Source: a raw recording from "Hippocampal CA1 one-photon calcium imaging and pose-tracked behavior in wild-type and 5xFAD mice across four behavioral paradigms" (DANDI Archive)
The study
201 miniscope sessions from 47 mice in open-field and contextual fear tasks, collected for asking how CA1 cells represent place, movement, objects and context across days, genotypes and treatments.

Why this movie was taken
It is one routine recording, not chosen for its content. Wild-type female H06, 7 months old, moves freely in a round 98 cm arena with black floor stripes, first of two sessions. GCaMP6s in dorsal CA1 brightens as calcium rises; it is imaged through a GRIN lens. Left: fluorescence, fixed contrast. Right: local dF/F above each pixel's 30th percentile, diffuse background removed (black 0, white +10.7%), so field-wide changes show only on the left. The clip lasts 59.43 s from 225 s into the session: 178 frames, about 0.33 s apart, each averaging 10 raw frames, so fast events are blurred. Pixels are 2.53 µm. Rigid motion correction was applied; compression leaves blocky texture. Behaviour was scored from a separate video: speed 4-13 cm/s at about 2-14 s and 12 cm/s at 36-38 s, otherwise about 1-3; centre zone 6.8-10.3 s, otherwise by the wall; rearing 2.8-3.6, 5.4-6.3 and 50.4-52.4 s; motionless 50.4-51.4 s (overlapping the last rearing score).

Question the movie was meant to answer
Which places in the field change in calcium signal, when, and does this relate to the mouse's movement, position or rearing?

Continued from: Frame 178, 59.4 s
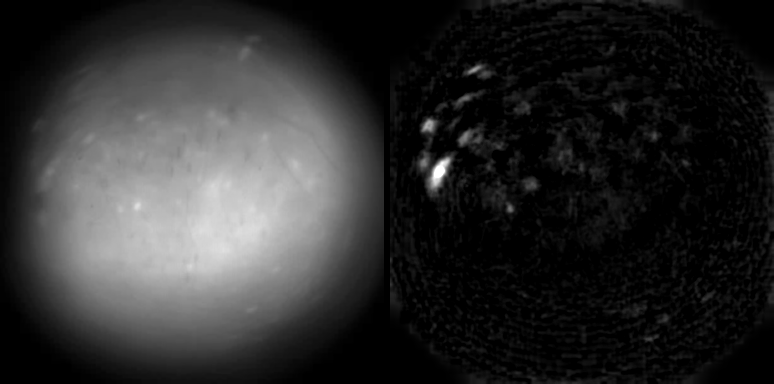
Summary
In CA1, a pyramidal cell that fires a burst admits calcium, which binds GCaMP6s and makes the cell brighten quickly and fade over seconds. Here only small, shifting groups were active at once. Two probable neighbouring somata stayed raised from the start and sank slowly to near baseline by 22.2 s. Around them, activity passed among left and central sources during running and rearing (2-8 s), then to two upper-left edge sources in the centre (8.7 s) and a broad patch at the centre exit (about 10.4 s). From 17 s, with the mouse slow by the wall, sources near the upper-left lens edge fired at staggered times. The compact one, probably the cell that fired at 8.7 s, fired again at 22, 27 and, most strongly, 35 s, then decayed over more than ten seconds. A mid-field source joined at 31.9 s. From 36.0 s the broad raw glow rose about 19%, peaking at 38.6 s, as the mouse ran. Two groups lit up around the run's end, the lower one where the centre-exit patch had been, then again at 41-44 s. A left cluster rose before the last rear, another source as that rear began, and a lower edge source was brightest at 59.4 s.

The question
The movie answers this partly. It shows clearly where and when calcium changed: the central and left field at first (0.0, 11.8 s), the upper-left edge and mid-field later (33.6 s), two groups beside the mid-field source (39.6 s), and the left edge at the end (59.4 s). The link to behaviour is weak. Many rises occurred while the mouse was slow and not rearing (22.2, 27.2, 43.0 s), and the left cluster preceded the last rear. One hazy source rose just as that rear began (50.4 s), but its site had also risen at 13 s without rearing. The glow's largest rise came with the 36-38 s run, yet it rose 6-7% near 28 and 42 s in a slow mouse, and in this mouse's session a week later it climbed about 14% in four seconds with almost no locomotion. Onsets around the centre crossing fit position coding, but the compact edge source and the centre-exit site were active again by the wall, and a single crossing cannot separate place from speed.

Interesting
1. Two neighbouring edge sources rose together at 8.7 s, while the mouse ran through the centre, and again at 34.9 s, when it was slow by the wall; at 56.4 s the outward one rose alone. They may share an input not tied to one place or speed. That the sites repeat is fairly certain; the shared input is not, and lens-edge blur could mix them. Full-rate traces over the session, tested against shuffled event times, would show whether they pair more often than chance.

2. The lower of two groups beside the mid-field source led the upper by about a second at 42-43 s, but by less than a frame at 38-39 s, and at 10.4 s the lower site rose without the upper. A fixed sequence is therefore unlikely; partly shared input is possible. Confidence is low with three episodes. More episodes at full frame rate would settle the order.

3. The bright pair stayed raised through slow movement, running, rearing and the centre crossing, then sank over about 20 s and regained only a faint flicker in its upper member near 54 s. Sustained firing, perhaps in interneurons, is possible, but several compact spots sank with it while other resting cells kept their brightness, which also fits a slow tilt or focus drift. Confidence is low. Later recording, cell-type labelling and imaging at a second focal depth would help.

